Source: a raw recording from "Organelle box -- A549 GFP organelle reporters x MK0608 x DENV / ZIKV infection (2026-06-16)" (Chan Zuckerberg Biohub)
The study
Live A549 human lung adenocarcinoma cells, each well with one GFP organelle marker and one mCherry virus reporter, are filmed with dengue, Zika or no virus, and with MK-0608 (an inhibitor of viral genome replication) or its solvent DMSO.

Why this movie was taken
It is one field of many in the collection, not chosen for what it shows. Well B5 is uninfected with 30 µM MK-0608, a drug-only control for the Zika wells. Top left: GFP-TOMM20 (mitochondrial outer membrane), a maximum projection that may miss part of the cell depth. Top right: label-free phase, one plane. Bottom left: mCherry pAL17, a Zika translocation sensor; from general knowledge, such sensors sit in the endoplasmic reticulum and move to the nucleus when the viral protease cuts them. Bottom right: merge, GFP green, mCherry magenta. Spinning-disk confocal, 0.353 µm per pixel; four frames at 0, 6, 12 and 18 h after the first. Cells can move, divide or detach unseen between frames. Fixed contrast, gamma 0.7, bright parts can saturate; no correction for bleaching, drift or focus. Fields of one well may overlap.

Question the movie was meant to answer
Without virus but with the drug, what do the mitochondria, the sensor's distribution and the cells look like over 18 h, and does anything change?

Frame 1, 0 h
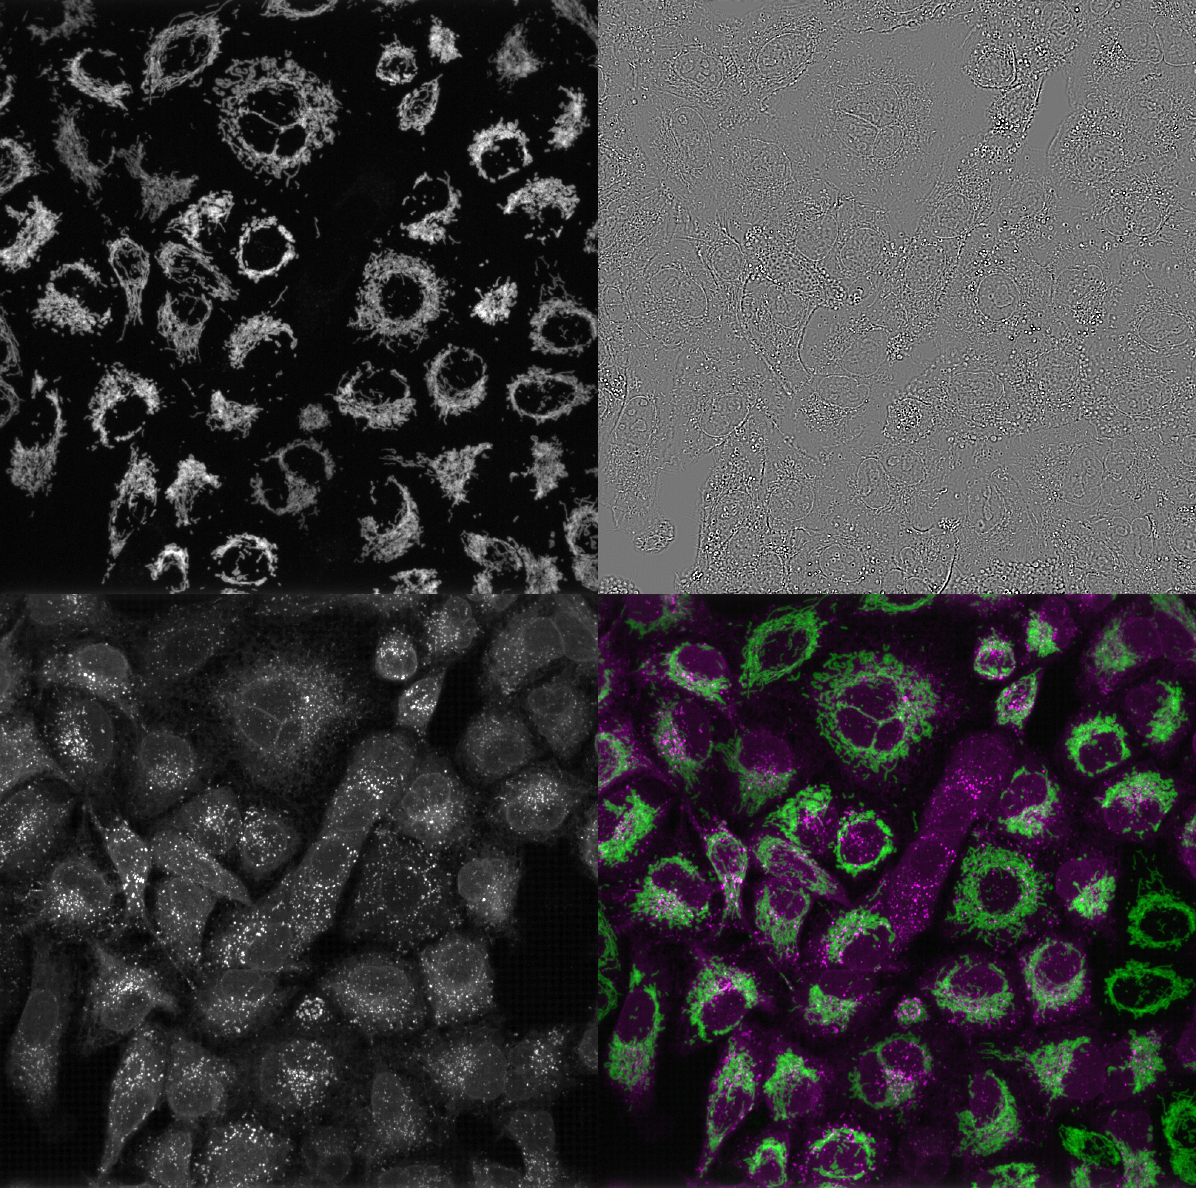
These A549 lung cancer cells carry two separate readouts. GFP-TOMM20 marks the mitochondrial outer membrane, whose network is continually reshaped by fusion, fission and transport along microtubules. The pAL17 sensor should stay at the ER until Zika protease cuts it and frees mCherry to enter the nucleus. With no virus, neither protease nor viral polymerase is present, so the well tests the drug's own effects. MK-0608 is 7-deaza-2'-C-methyladenosine, and its close relative 2'-C-methyl-ATP is taken up by mitochondrial RNA polymerase in vitro and stops the growing RNA [PMC3499576], making mitochondria a sensible place to look for toxicity.

At the start, most cells keep dense, largely tubular mitochondria in rings, crescents or one-sided patches by the nucleus, with no widespread fragmentation. One very large cell has mitochondria running in clefts between nuclear lobes or several nuclei, probably after failed division. Expression is mosaic: a long, end-to-end pair of cells, in which two nuclei can be made out, carries the sensor with almost no GFP-TOMM20, while some neighbours show the reverse.

The sensor fills the cytoplasm and gathers in puncta, possibly lysosomes, where mCherry resists degradation. Many nuclei also carry diffuse signal, some about as bright as their cytoplasm, so nuclear mCherry alone cannot signify infection here. The cells are mostly spread and attached, with a few small, rounded ones.

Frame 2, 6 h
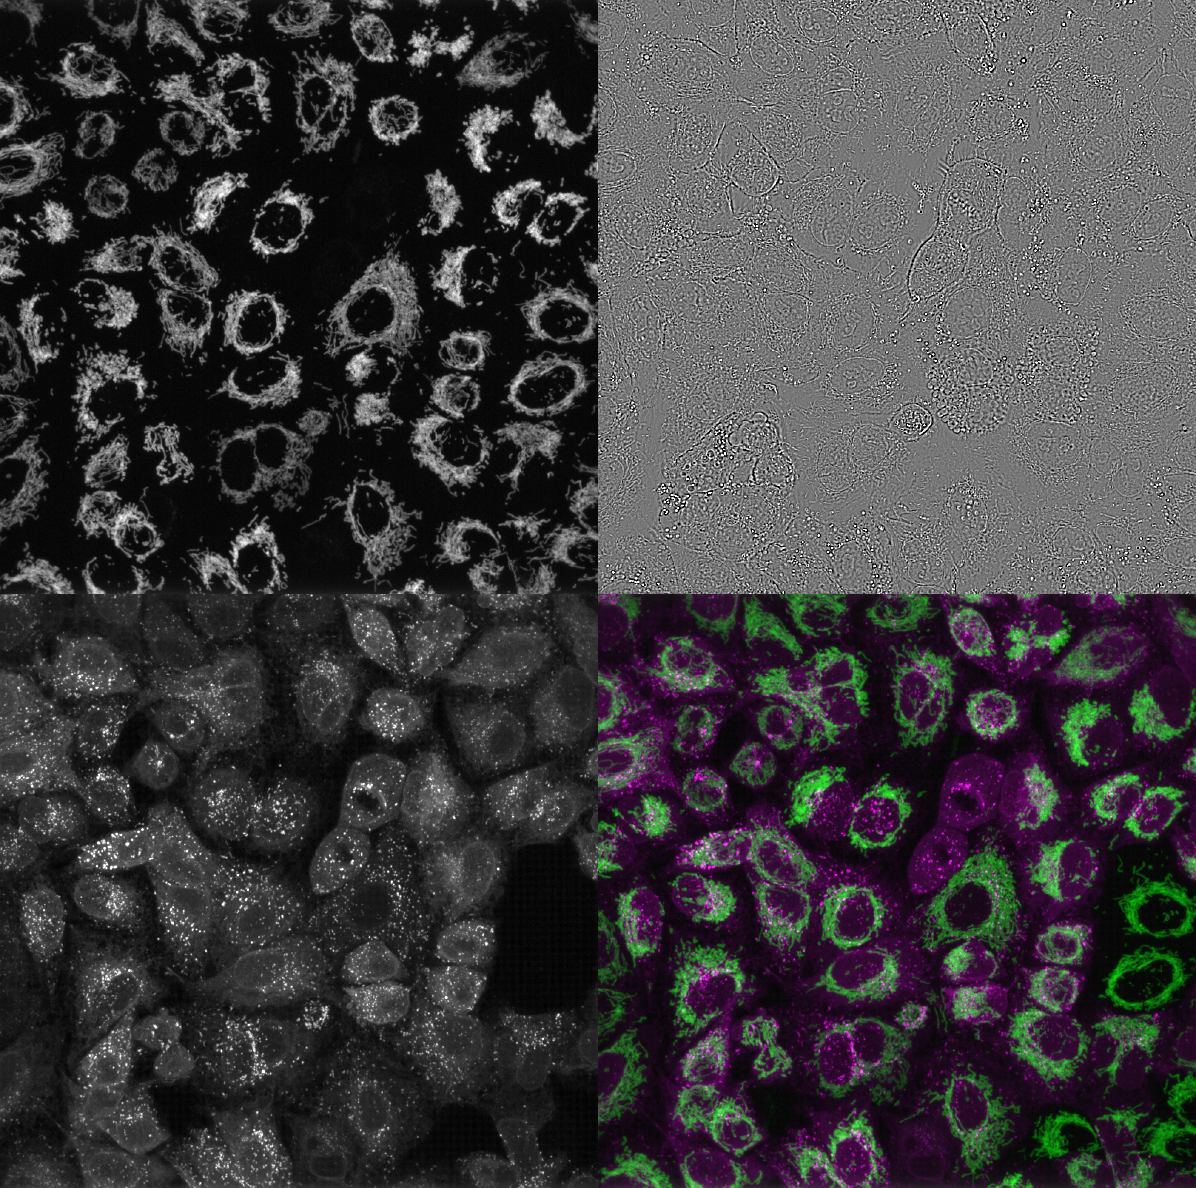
The cells are dividing under MK-0608, and this frame catches some in the act. The two touching sensor-bearing cells nearly lacking GFP-TOMM20 have rounded up, with thick phase edges and retraction fibres, and the even nuclear signal in each has given way to a central patch that excludes the sensor. Condensed chromosomes would do this, so both cells are probably in mitosis together. Elsewhere two blebbing lobes are joined by a waist with mitochondria running through it, as in late cytokinesis; in HeLa cells mitochondria are known to gather at the furrow [PMC3749163]. Two cells side by side at 0 h have each given way to a close pair, and two dim-mitochondria cells to four small ones. Where the giant cell lay, two cells sit side by side, each with a cleft, several-lobed nucleus, so it probably divided into two still abnormal cells.

Mitochondria remain mostly tubular through this turnover. One cell's perinuclear ring has become a tapered network with long tubules, probably following its change of shape along microtubules, and two sensor-negative neighbours keep filamentous rings. This argues against early, gross damage to mitochondrial shape, but does not test respiration or mitochondrial transcription. The sensor stays cytoplasmic and punctate, with variable nuclear signal and no general shift into nuclei, as expected without viral protease.

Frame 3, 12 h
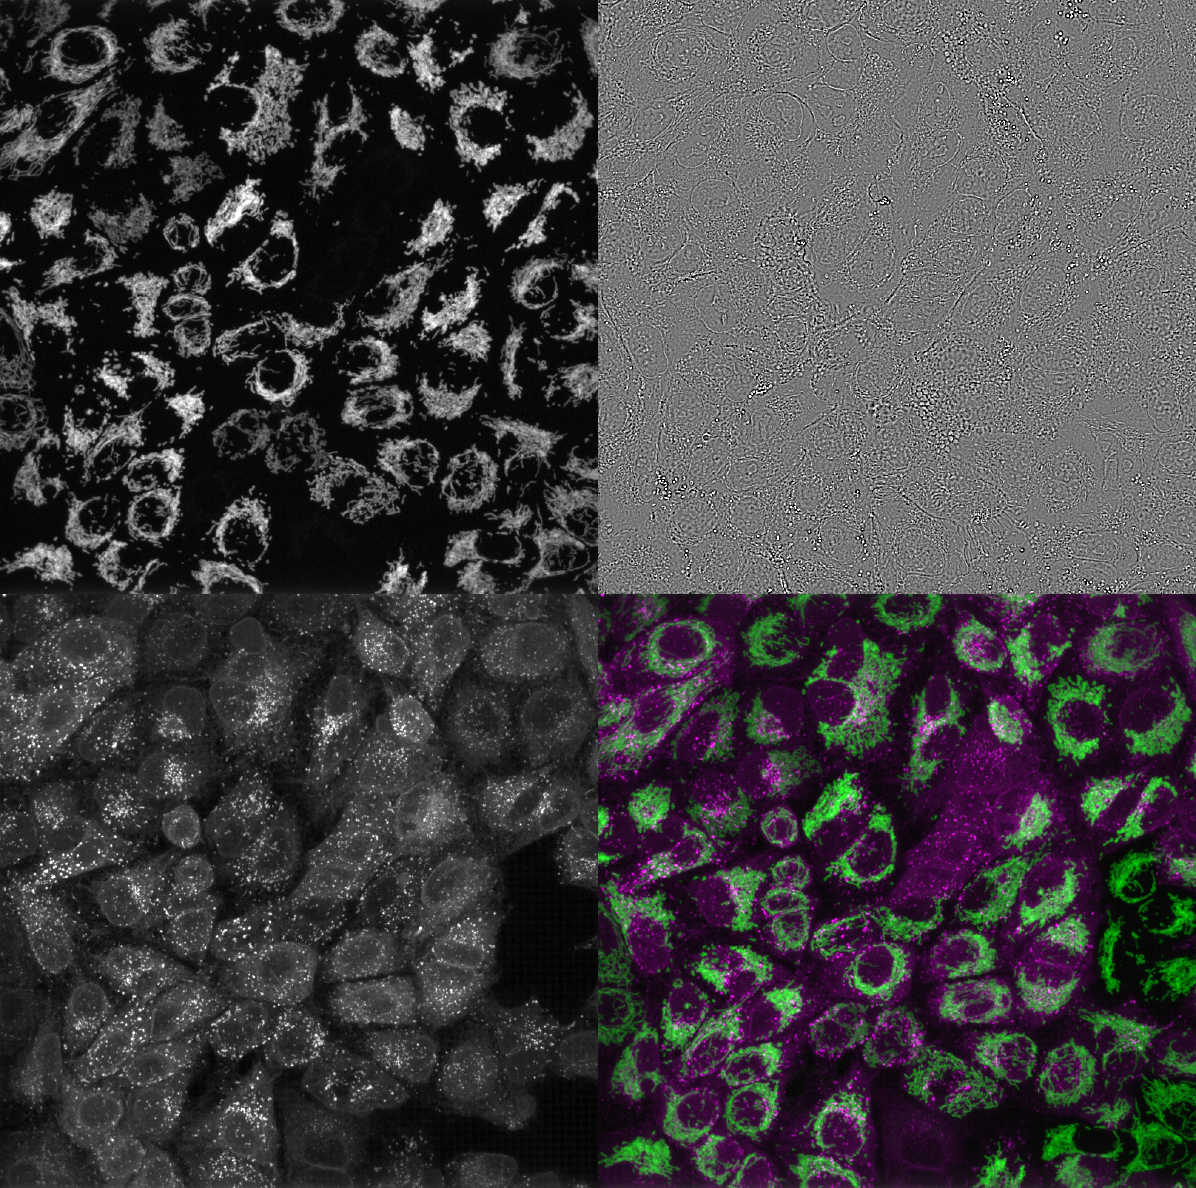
The cells that were dividing have finished and are spreading, as expected of a cycle still running under MK-0608. The two rounded sensor-bearing cells nearly lacking GFP-TOMM20 have flattened, and four nuclei, each outlined by a faint mitochondrial rim, now lie in their place, so both probably completed division. The two sensor-negative neighbours have likewise become four in the same sensor-free patch. The small, dim-mitochondria cells appear to have opened their compact rings into wider networks, and a stacked pair of small cells has enlarged, its clumped mitochondria now reaching around the nuclei. The two cells at the giant cell's site remain, still with several nuclei or lobes. Division probably continues: a row of four small cells with tight mitochondrial rings lies where two larger neighbours sat, though no cell is clearly in mitosis in this frame.

Mitochondria stay mostly tubular. A few cells contain short pieces, but their share over the whole field has not risen, so there is no drug-wide shift toward fission. The sensor remains cytoplasmic and punctate with no general nuclear shift. Puncta gather beside the nucleus in some cells, consistent with lysosomes clustering near the microtubule-organising centre, but no lysosomal marker tests this.

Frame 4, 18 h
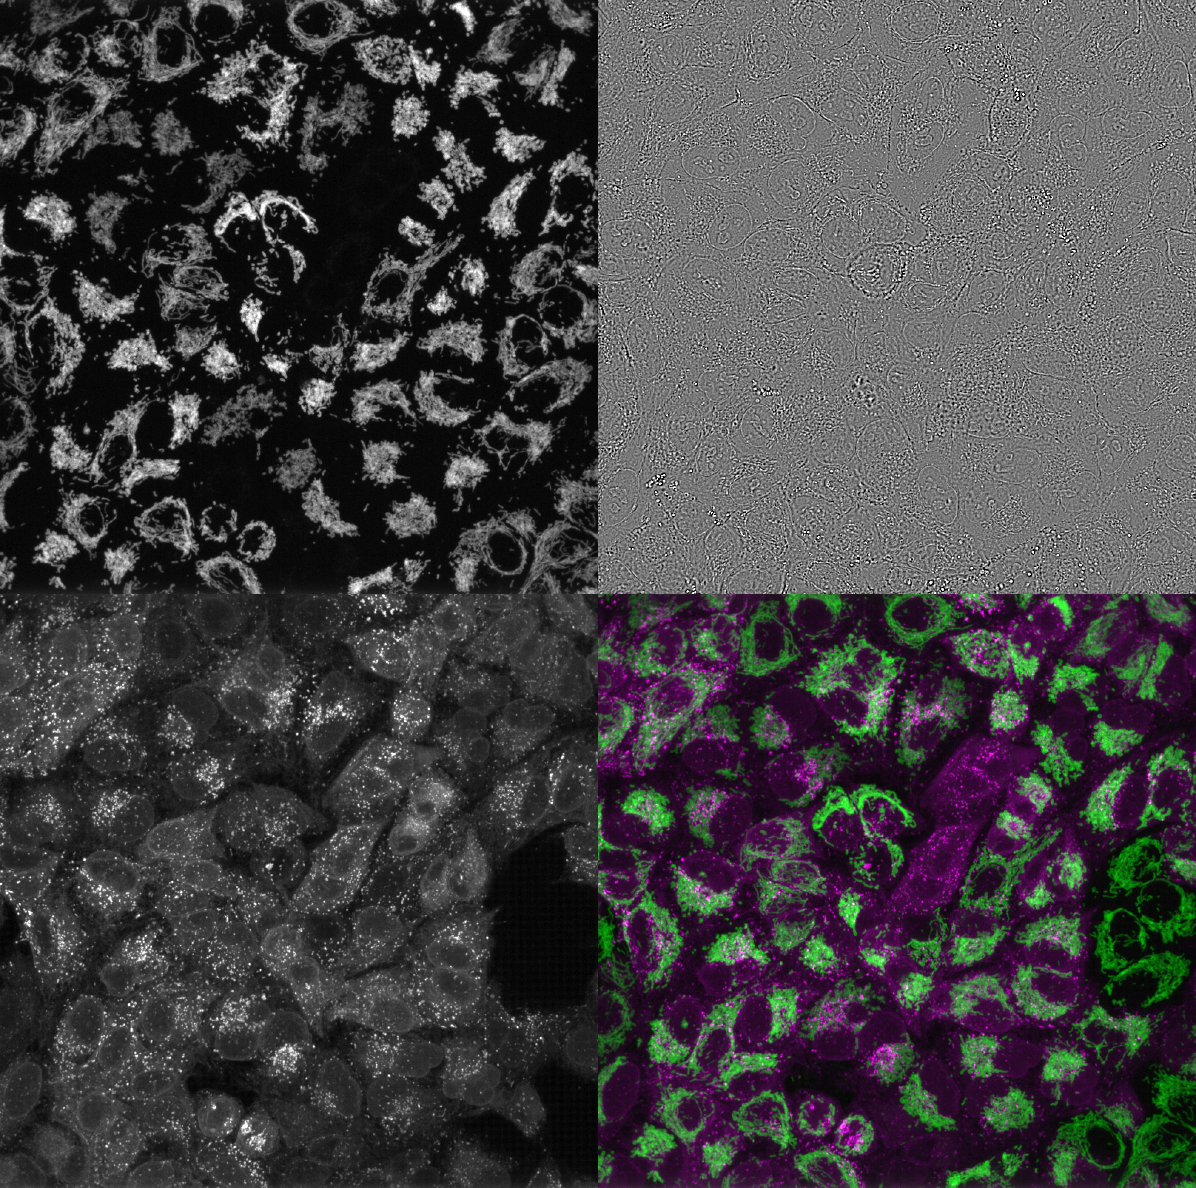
The cells are still spreading after division under MK-0608, and the field is fuller. The row of four small cells has probably opened out: where it lay, broad cells now carry long, loosely spaced tubules. A small, rounded pair near the lower edge, with tight mitochondrial rings and bright sensor puncta, probably divided recently. The sensor-bearing group nearly lacking GFP-TOMM20 persists with four nuclei in two neighbouring couples, and the four sensor-negative cells keep filamentous networks.

Many mitochondria sit as a compact patch on one side of the nucleus, but rings also persist, and such patches were present from the start. Any increase since 12 h is modest, and crowding could explain it by narrowing cells and gathering organelles near the microtubule-organising centre. Within dense patches, projection overlap hides whether tubules have shortened, so mild, late drug stress cannot be excluded. One bright network belongs to two brightly labelled neighbours recognisable since 0 h, with a third, rounded body about 19 µm across pressed against them. That body is sharply edged and granular in phase, holds short mitochondrial pieces and has a sensor-poor centre; it could be a cell entering mitosis or an isolated stressed one.

The sensor shows no general nuclear shift, as expected without protease.

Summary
A549 cells continually reshape their mitochondria by fusion, fission and transport, while the pAL17 sensor should stay at the ER unless Zika protease frees its mCherry. This well contains MK-0608 but no virus, so it tests the drug alone. At 0 h, spread cells held dense, mostly tubular mitochondria around or beside their nuclei, with the sensor in cytoplasm and puncta. At 6 h division was caught: two touching sensor-bearing cells nearly lacking GFP-TOMM20 had rounded up with sensor-excluding centres, probably mitotic chromosomes, and another cell was probably in late cytokinesis. The giant cell had probably split into two cells that still had cleft nuclei. By 12 h four nuclei lay where the two rounded cells had been, two sensor-negative cells had become four, and a row of four small cells suggested further division. By 18 h the field was more crowded, with GFP-TOMM20 covering about 42% of it against 31% at the start. Mitochondria stayed largely tubular wherever they could be resolved, and the sensor never shifted generally into nuclei.

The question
Largely answered for gross effects. All four frames show that, without virus, most cells stay attached and divide, with mostly tubular mitochondria and a cytoplasmic, punctate sensor with variable nuclear signal. What changes is crowding, as cells divide and spread. One uninfected DMSO field filled similarly (GFP-TOMM20 cover 30% to 45%), and two other drug fields of this well did too, so nothing here points to a drug block of growth. The same comparison bounds the readouts: in one Zika-infected DMSO field, nuclei turn evenly bright with mCherry by 12 h and short mitochondrial pieces become commoner, and neither happens to a comparable extent here. Compact one-sided mitochondria also occur in DMSO, so they cannot be assigned to MK-0608. Single fields cannot exclude a small effect, projection overlap hides mild shortening, shape does not report respiration or mitochondrial transcription, and six-hour gaps could hide deaths or slower cycling.

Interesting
1. Reporter expression looks inherited. Two sensor-bearing cells nearly lacking GFP-TOMM20 give a group with four nuclei and the same labelling, and two GFP-TOMM20 cells without sensor near the right edge become four by 12 h. Stable silencing or absence of a transgene could explain this; fairly sure, though lineages were not followed continuously. Track lineages at short intervals and sequence or sort the cells. Sensor-negative cells would be blind to infection.

2. Some uninfected nuclei are about as bright with mCherry as their cytoplasm, though not brighter like those in the infected field. Leakage, cleavage by host proteases or out-of-focus signal could produce this. The signal is clear, its cause uncertain. Use a nuclear stain, optical sections, a cleavage-site mutant and a blot for free mCherry.

3. A giant cell with a lobed nucleus or several nuclei seems to divide under the drug into two cells that keep cleft nuclei. Failed cytokinesis in an earlier cycle, common in cancer lines, could explain its origin, and nothing ties it to MK-0608; moderately sure, since the division itself was not seen. Film with a DNA marker every few minutes and count multinucleate cells with drug and DMSO.

